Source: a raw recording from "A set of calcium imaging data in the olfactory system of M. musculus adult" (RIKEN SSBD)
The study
The authors use in vivo two-photon GCaMP imaging in adult mice to record sensory neurons, their axon terminals in olfactory bulb glomeruli, and mitral/tufted cells, comparing activity during nasal airflow and during odors at several dilutions.

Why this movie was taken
It is one recording of that collection, a full-field trial with butyric acid (1:100, inferred from the file name) in a living, tracheotomized mouse with artificial sniffing (one cycle per 0.6 s, inferred). GCaMP3 is in mitral/tufted cells of the olfactory bulb (dendrites in glomeruli, inferred); it brightens when calcium rises. Both panels show the same 509 x 509 µm field. Left: fluorescence in gray. Right: dF/F against the mean of 48-53 s; black no change, red +30%, yellow +80%, white +150% or more, blue -25%, cyan -50%. 88 frames, 0.429 s apart (3-frame running mean), cover 39.9-77.3 s of an 81 s recording. Stimulus times are not recorded; odor onset at about 55 s is inferred from sampled trials in the series, and the offset is unknown. There is no motion or bleaching correction, and single sniffs cannot be resolved; fast flicker or banding may be aliasing.

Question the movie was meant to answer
Does mitral/tufted fluorescence change around the time of butyric acid delivery and, if so, where, when and in which direction?

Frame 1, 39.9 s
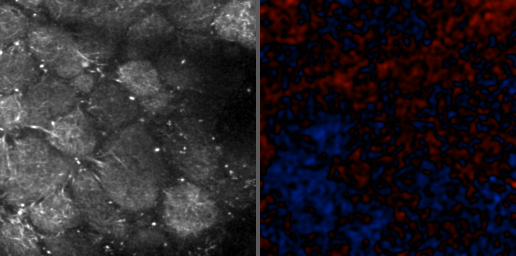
The mitral and tufted cells of the olfactory bulb show themselves here through their apical dendrites, which branch into dense tufts and fill the rounded glomeruli with GCaMP3. Bright strands converging between several glomeruli are probably dendrite bundles; the darker surround holds tissue with little sensor, likely including juxtaglomerular cells and vessels.

From other work, the sensory axons entering a glomerulus carry a single odorant receptor type and release glutamate onto these tufts, while periglomerular and short-axon cells inhibit both sides of the synapse and couple neighbouring glomeruli. Each glomerulus is therefore an input channel whose output can rise or fall. Because the airway is bypassed, artificial sniffing sets nasal airflow, which can itself drive some channels. Butyric acid, a short-chain fatty acid, will test which channels its receptors recruit and which are suppressed.

About 15 s before the inferred odor onset, the tufts are at rest or under ongoing drive, with no glomerulus strongly active. Calcium signal is modestly below the later reference level in a group of neighbouring glomeruli and slightly above it elsewhere. These patches are broad and mostly cross glomerular borders, so they could reflect slow shared activity, but slight focus drift or bleaching could also produce them.

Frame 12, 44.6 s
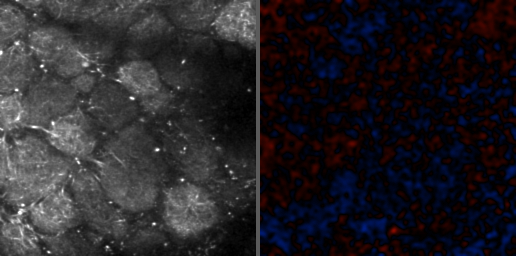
The mitral and tufted cells are still in their pre-odor state, with calcium in their tufts wavering weakly around the reference level and no glomerulus strongly recruited. The neighbouring glomeruli that began below reference were slightly above it within about a second, then went back and forth. Such quick reversals argue against bleaching, and against the slow shared activity suggested earlier, as the main cause there.

One small glomerulus wedged between two large ones was slightly high at 40.8 s and low from 42.9 s onward. This roughly glomerulus-shaped change hints that its tuft shares a common drive, but it is barely larger than the surrounding fluctuation. Ongoing airflow could modulate tufts through sensory input and local inhibition, yet aliased sniff cycles or small tissue movements could look the same. The dendritic architecture is unchanged, so a butyric acid response will have to exceed this restless baseline and persist within glomerular borders.

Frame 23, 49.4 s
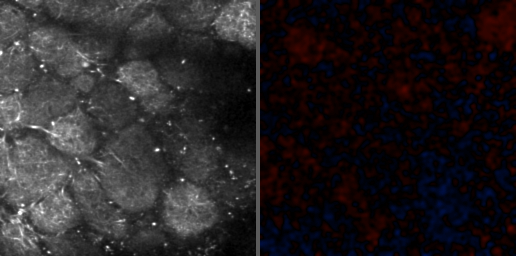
The mitral and tufted cells are still in their pre-odor state, but some of the baseline wavering now follows individual glomeruli. At 48.5 s calcium signal dips by 3-5% over the dim glomerulus beside the large one with radiating dendrites, over a large glomerulus on the opposite side of the field, and over the bright glomerulus bordering a dim round one between them. By 49.4 s these dips have largely faded. The bright one also dipped at 45.5 s and was slightly above reference at 46.3 and 49.4 s, so its tuft wavers both ways.

This supports channel-by-channel modulation more than the border-crossing patches first described. Mitral and tufted cells sharing a glomerulus receive common sensory input and local inhibition, so airflow could probably move their dendrites together. Aliased sniffs or slight tissue movement could still mimic it. The last 1.4 s fall inside the reference window, so small opposite swings around zero are expected and do not indicate odor responses.

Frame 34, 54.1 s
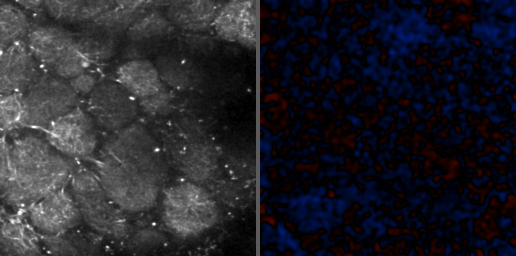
The mitral and tufted cells still show no sustained odor response, but their baseline wavering now follows single glomeruli more clearly. The tuft where the bright dendrite bundle ends is slightly above reference at 51.1 s, dips at 51.9 s and is near reference at 52.4 s. At 53.2 s calcium signal falls modestly across much of the field, most clearly, by 7-8%, in the bright glomerulus bordering the dim round one and the bright one at the field corner. By 54.1 s both have partly recovered, while dips remain over a dimmer glomerulus near them and over a bright one on the opposite side.

Several channels, including these two, the bundle-end tuft and the glomerulus with radiating dendrites, have swung about every 1.5 s since the start, while the dim surround has not. A 0.6 s sniff sampled every 0.429 s would alias to just that period, so the wavering is probably airflow-locked drive to selected channels, and frame averaging makes it look several times smaller than it is. Movement locked to the sniffs remains possible. The broad 53.2 s dip precedes the inferred odor onset and quickly eases, so it is not evidence of suppression by butyric acid.

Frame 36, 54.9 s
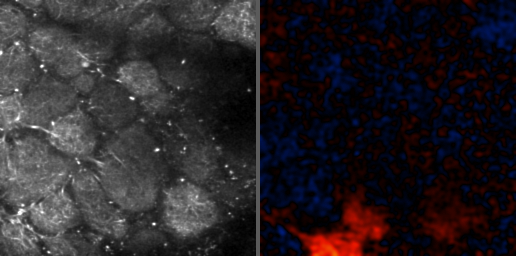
The mitral and tufted cells now enter what is probably the odor response. Over about one frame, calcium rises abruptly in the tufts of two neighbouring glomeruli, which were flat or slightly low at 54.5 s. The dim glomerulus cut by the field edge reaches roughly +35%, and the dim one beside the largest smooth glomerulus about +15% in the half nearer that edge. The glomerulus with radiating dendrites, at +5%, hardly exceeds its earlier wavering.

The two rises fit the inferred onset, though frame averaging blurs their exact start. Butyric acid has probably recruited receptors feeding these channels, so that sensory glutamate depolarizes the tufts and opens calcium channels, perhaps amplified by external tufted cells. Both lie where the line-by-line scan probably arrives last, and the earlier-scanned half of the second glomerulus is still flat, so being first may reflect scan timing rather than faster drive. The bright, compact glomerulus wedged against them, scanned at nearly the same moment, stays near reference, which suggests weaker or later input and argues against movement or general spillover. The upper corner glomerulus is still modestly low, but was before onset, so suppression is unproven.

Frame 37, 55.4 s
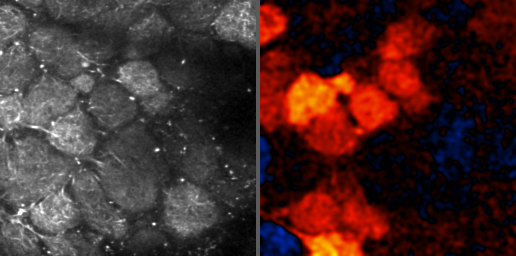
The mitral and tufted cells now carry a much broader but still selective odor response. Within one frame, calcium in a large glomerulus and the tiny one touching it jumps from reference to roughly +55%, and several neighbours gain about 15-35%, with sharp glomerular borders. The largest smooth glomerulus stays near reference. Butyric acid has probably recruited many receptor types, as strong odors do elsewhere.

The bright, compact glomerulus near the first responders rises to about +25%, so its earlier silence was a lag of about one frame, perhaps from weaker or later sensory drive. The glomerulus with radiating dendrites is back near reference, so it has not joined. The apparent spread across the field is probably line-by-line scanning that caught the odor mid-frame, rather than activity travelling between glomeruli.

A glomerulus at the corner beside the first responders drops by roughly 10%, and one cut by the side edge by slightly less, possibly through periglomerular or short-axon inhibition or loss of airflow-driven input; they must persist to count as suppression. The opposite corner glomerulus, low earlier, is now slightly raised.

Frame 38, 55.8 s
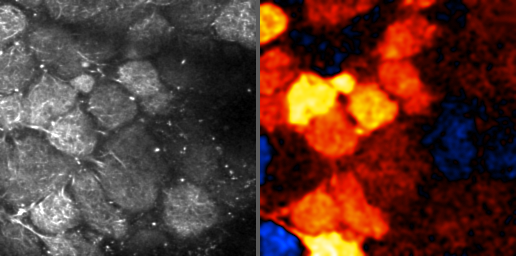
The mitral and tufted cells are deepening the odor response mostly within channels already recruited. Calcium in the large glomerulus and its tiny partner climbs to roughly +95-110%, their dim round neighbour about doubles to +70%, and the tuft cut by the field edge passes +100%. Sensory glutamate is probably still depolarizing these tufts, but averaging over three frames would turn even an abrupt step into this ramp, so the true rise may have been faster.

Selectivity holds: a large glomerulus lying between two active clusters stays near reference, arguing against light or transmitter simply spilling over. The largest smooth glomerulus, silent before, now rises to about +15%, so its input may be weaker or later.

The corner glomerulus beside the first responders falls further, to about -20%, and the one cut by the side edge to about -12%, strengthening the case for suppression. A dim, distant glomerular area also dips by roughly 7%, but its low baseline makes that less certain. Lateral inhibition or lost airflow drive could explain these falls. Opposite changes in neighbouring glomeruli are hard to attribute to movement.

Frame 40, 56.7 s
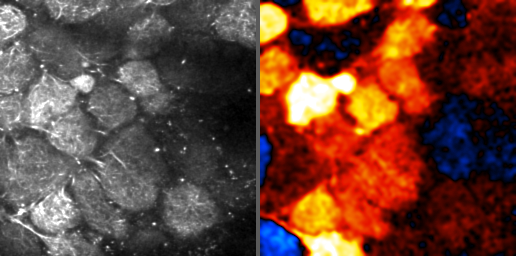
The mitral and tufted cells are no longer following one common ramp: some channels keep climbing while others level off or fade. Calcium in the large glomerulus and its tiny partner reaches the +150% display ceiling within a second, and the glomeruli along the upper field edge also strengthen sharply. The largest smooth glomerulus climbs to about +35% over its whole area, so its earlier silence was mainly a delay of one or two frames. The dim round neighbour peaks near +80% at 56.2 s and has already slipped to about +70%.

The compact glomerulus pulls well ahead of the first responder beside it, about +70% against +37%, and the bright glomerulus touching the large, strongest one drops from about +43% to +30% as its neighbour rises. Such divergence probably reflects different sensory drive over successive sniffs, with receptor adaptation or periglomerular inhibition trimming some channels.

The corner glomerulus reaches about -28%, the one cut by the side edge about -19%, and the distant dim area stays near -7%, which strengthens the case for suppression. Excited and suppressed mitral/tufted glomeruli share one field in awake mice too [PMC11908152], though whether inhibition or lost airflow drive acts here remains open.

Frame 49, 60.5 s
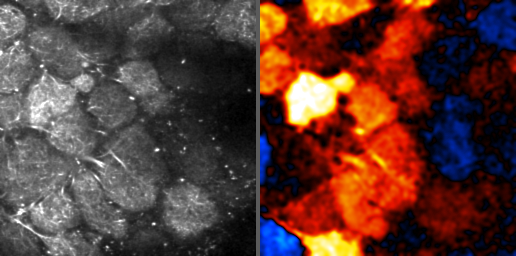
The mitral and tufted cells shift from a widening response to a redistributed one: many channels decay, a few hold or grow. Calcium in the dim round glomerulus falls from about +70% to +50%, mostly by 58.0 s. The strongest glomerulus stays close to +150%, while its tiny partner sinks toward +105%, so the touching pair are separate channels.

The compact glomerulus drops from about +70% to +22%, while the first responder beside it climbs from about +37% to the mid-forties, reversing their order. The largest smooth glomerulus keeps its slow plateau. Odor offset alone would not explain these rises. Receptor adaptation and periglomerular inhibition probably trim some channels, while slower excitation sustains others.

The lower-edge corner glomerulus stays suppressed, as does the one cut by the side edge. From 59.2 s the upper corner one, mildly raised until 57 s, also slips below reference, to about -10%, a late and modest decrease. Dendrite strands at the bundle brighten and a dim glomerulus emerges above the strongest pair, to about +15%; calcium could explain both, but so could a small focus shift.

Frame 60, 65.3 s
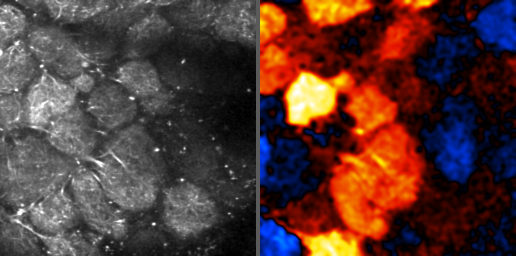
The mitral and tufted cells settle into a slower, more polarized state: many weakly excited channels fade, a few hold, and mild suppression reaches another glomerulus. Calcium in the strongest glomerulus eases to about +120%, and its tiny partner declines faster, from about +107% to +61%. The compact glomerulus keeps falling, to near +13%, while the first responder beside it holds near +45% and the largest smooth one edges up to about +42%. Odor offset or bleaching alone would not predict such different courses; sustained sensory input to some channels, with adaptation or inhibition in others, probably does.

A large glomerulus across the dendrite bundle from the largest smooth one turns from about +3% to -3% by 63.5 s and -5% at the end, a small change. The upper corner glomerulus deepens from about -10% to -15%, and the distant dim one from -10% to -14%. Either delayed periglomerular or short-axon inhibition or lost airflow drive could explain this. The bundle strands stay raised, so their brightening was not a brief movement, though a lasting focus shift remains possible.

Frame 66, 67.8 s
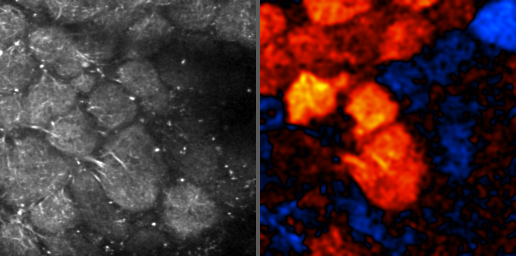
The mitral and tufted cells abruptly leave the sustained response: calcium declines only slowly until 67.0 s, then many channels change together within two frames. The strongest glomerulus drops from about +110% to +56%, and the tuft cut by the lower field edge also falls steeply. The first responder beside the compact glomerulus falls from about +43% to slightly below reference.

Butyric acid has probably been withdrawn, ending sensory glutamate release while the tufts clear calcium; the exact offset is blurred by frame averaging. Suppression lifts in parallel: the large glomerulus across the bundle returns to about reference, and the lower corner and side-edge ones largely recover, as expected if odor-driven inhibition or lost airflow drive is ending.

The reset is not uniform. The dim round glomerulus rebounds from about +38% to +50% and some weak upper channels rise, possibly OFF responses through release from inhibition; neurons surrounding mouse glomeruli can respond to odor offset [PMC3578271]. A nearby bright glomerulus dips below reference, the upper corner one deepens to about -25%, and the largest smooth one holds near +35%. Such opposing, glomerulus-bounded changes make movement alone unlikely.

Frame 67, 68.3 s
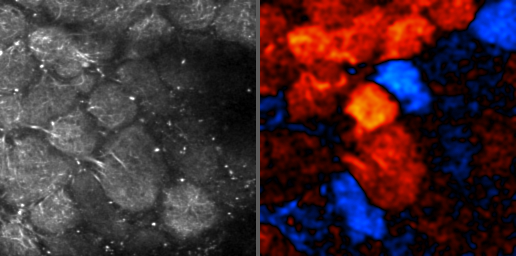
The mitral and tufted cells continue their post-odor reset, and some channels now overshoot into suppression while others rebound. Calcium in the strongest glomerulus falls from about +56% to +18%, its tiny partner falls too, and the tuft at the lower field edge nears reference, consistent with sensory drive ending and calcium clearing.

The bright glomerulus bordering the dim round one plunges from slightly below reference to about -32%, and the first responder beside the compact glomerulus reaches roughly -20%. Since baseline calcium partly reflects ongoing activity, these drops probably mean that tonic or airflow-driven firing is transiently silenced, through lingering periglomerular inhibition, after-hyperpolarization or receptor adaptation. Meanwhile the lower corner and side-edge glomeruli, suppressed during the odor, pass slightly above reference.

The dim round glomerulus holds near +50% and upper glomeruli climb to about +30-40%, strengthening the case for OFF excitation there. The largest smooth glomerulus, which held in the last frame, now eases to about +20%, so its decay was only later. The upper corner glomerulus remains suppressed.

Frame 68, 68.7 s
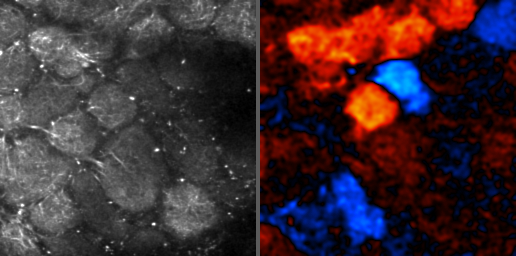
The mitral and tufted cells now separate into channels whose odor response is ending and channels with a distinct post-odor state. Calcium in the strongest responder sinks from about +18% to near reference, and the largest smooth glomerulus drops from about +19% to +6% over its whole area. The dendrite strands entering it fade too, so at least part of their signal was probably calcium rather than a lasting focus shift. Sensory drive has probably ended there, leaving clearance and GCaMP3's slow decay.

The dim round glomerulus instead holds near +50%, and the upper chain stays raised, with its end member reaching about +40% and the one next to the suppressed corner about +32%. Holding while others decay suggests continuing excitation, perhaps from disinhibition or returning airflow drive.

The suppressed neighbour of the dim round glomerulus deepens to about -40%; its baseline is bright, so the fall is a large loss of signal. The first responder stays near -23%, while upper-corner suppression begins to ease. The lower corner and side-edge glomeruli, suppressed during the odor, now sit about 10% above reference, a small rebound.

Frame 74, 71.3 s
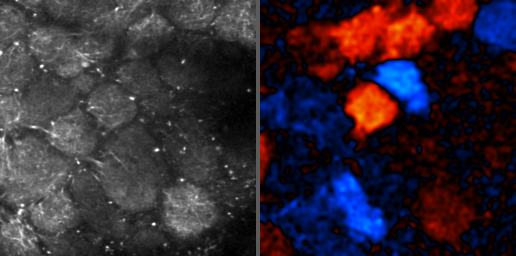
The mitral and tufted cells move from an abrupt reset to slow, channel-specific recovery. Calcium in the dim round glomerulus eases only slightly, to about +44%, while three members of the upper chain stay near +27-37%. The strongest responder lost its signal in under two seconds, so GCaMP3's decay alone cannot explain this persistence; these tufts are probably still being driven, through disinhibition, returning airflow input or lasting dendritic depolarization.

The upper chain's end member, farthest from the suppressed corner, instead fades gradually from about +40% to +8%, showing that the chain contains separate channels. The largest smooth glomerulus reaches reference, and the strongest responder itself settles about 7% low, perhaps a mild after-suppression.

The dim round glomerulus's suppressed neighbour and the upper corner recover only slightly, and the first responder stays near -24%, suggesting lingering inhibition or reduced sensory drive. The side-edge glomerulus, suppressed during the odor, climbs to about +20%, another rebound. The glomerulus with radiating dendrites rises faintly, fades and returns, so this may be aliased sniffing.

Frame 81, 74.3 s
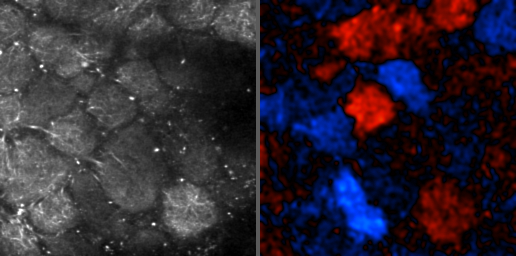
The mitral and tufted cells are drifting back toward baseline from both directions, but each channel moves at its own pace. Calcium in the dim round glomerulus falls from about +44% to +25%, while its suppressed neighbour recovers from roughly -34% to -19%, mostly by 73.4 s. Bleaching would not raise one channel while lowering the next. The paired return fits waning excitation in one and lifting inhibition in the other, though it does not prove that one drives the other.

Upper-chain members also ease at different rates, one from about +33% to +9%, the next halving to +15%, and the one beside the suppressed corner only to +19%, probably as the OFF drive runs down. The first responder stays near -23%, so its suppression lasts longest, through persistent inhibition or reduced sensory drive. The upper corner, which also swings with the probable sniff alias, has lightened only slightly, to about -12%.

The glomerulus where the dendrite bundle ends slips gradually to about -12%, together with an entering strand. This may be late suppression, but slight focus drift remains possible. The radiating-dendrite glomerulus again fades and returns, as aliased sniffing could produce.

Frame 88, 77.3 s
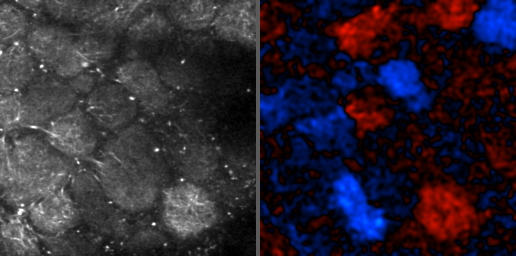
The mitral and tufted cells near the end of the clip with the excitatory rebound running down, while suppression lasts longer. Calcium in the dim round glomerulus falls from about +25% to +9%, and the remaining signal is patchy and weakest toward its suppressed neighbour. Waning OFF drive could leave subsets of dendrites active, but a slight tissue shift could also make it uneven. Two upper-chain members ease more slowly.

The suppressed neighbour and upper corner glomerulus lighten to about -10% by 76.9 s, then return to about -20% in one frame, just as the radiating-dendrite glomerulus jumps from about +6% to +17%. Before the odor the same two tufts rose and fell together, opposite to the radiating one, with the period expected of aliased sniffing. The step therefore probably belongs to that rhythm and does not show that recovery was lost. The scan probably reaches these glomeruli at different moments of a sniff, so opposite swings need not mean excitation in one and inhibition in another.

The first responder holds near -22%, over nine seconds after probable odor offset, outlasting GCaMP3 kinetics and suggesting persistent inhibition or reduced sensory drive; slow focus drift remains possible.

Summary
Mitral and tufted cells receive sensory glutamate through dendritic tufts in glomeruli, each normally supplied by one receptor type, while local interneurons inhibit and couple these channels. GCaMP3 here reports the summed tuft calcium of each channel. Until 54.5 s, calcium wavered weakly, in several glomeruli at the 1.5 s period that aliased sniffing would give, so airflow was probably already driving them. At 54.9 s two neighbouring tufts rose abruptly, and many more followed at 55.4 s. By 56.7 s the strongest channel reached the +150% display ceiling, while its neighbours rose less, later or not at all. The lower corner and a side-edge glomerulus fell within the first second, to about -28% and -20%; the upper corner one fell later, to -10% by 60.5 s and -20% by 67 s, and a large one near the dendrite bundle dipped only slightly. From 58 to 67 s many weak responses faded while others held, probably through different sensory drive, adaptation and inhibition. At about 67.4 s the pattern reset: strong responders collapsed, early suppression lifted and briefly overshot, other tufts rebounded, and two glomeruli fell well below reference. By 77.3 s most rebounds had shrunk, but several glomeruli remained suppressed.

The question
Yes: mitral/tufted fluorescence changes strongly in both directions, within glomerular borders. Increases start at 54.9-55.4 s and most peak by about 57 s. Their apparent start near the lower field edge is probably where the line scan stood when odor arrived, since that front shifts in two repeat trials; the compact and largest smooth glomeruli do lag. Decreases occur in the lower corner, side-edge, upper corner and, weakly, distant dim glomeruli. A second transition from 67.4 to 68.7 s brings decay, rebound and new suppression. The flat 54.5 s frame, opposite changes in neighbours, lateral drift below 1 µm and the same pattern in both repeats argue against bleaching or movement. The repeats support locking to the trial protocol, but without stimulus times or a blank-air trial, assigning onset and offset to butyric acid remains an inference.

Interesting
1. The dim round glomerulus peaked near +80% at 56.2 s, declined to +38%, then rebounded to about +50%. The rebound recurs in both repeats, so I am sure of it, not its cause: OFF excitation after release from inhibition, or returning airflow input. Vary odor duration while imaging sensory terminals and tufts together, then block GABA receptors.

2. Its bright neighbour was excited during the response, to about +50%, then fell to about -40% while the dim round one rebounded, in all three trials. They may inhibit each other, or differ in airflow drive; before odor this neighbour already wavered at the aliased sniff period, so losing airflow drive is plausible. Activate one glomerulus optically, silence short-axon cells, and stop the airflow.

3. The first responder stayed between -20% and -25% from 68.3 to 77.3 s, outlasting GCaMP3 decay. Both repeats show it too, and its pre-odor fluorescence is similar in all three trials, so bleaching is unlikely. This suggests persistent inhibition or reduced sensory input, though focus is uncorrected. Use longer recordings, a calcium-insensitive reference fluorophore, and trials with airflow stopped.

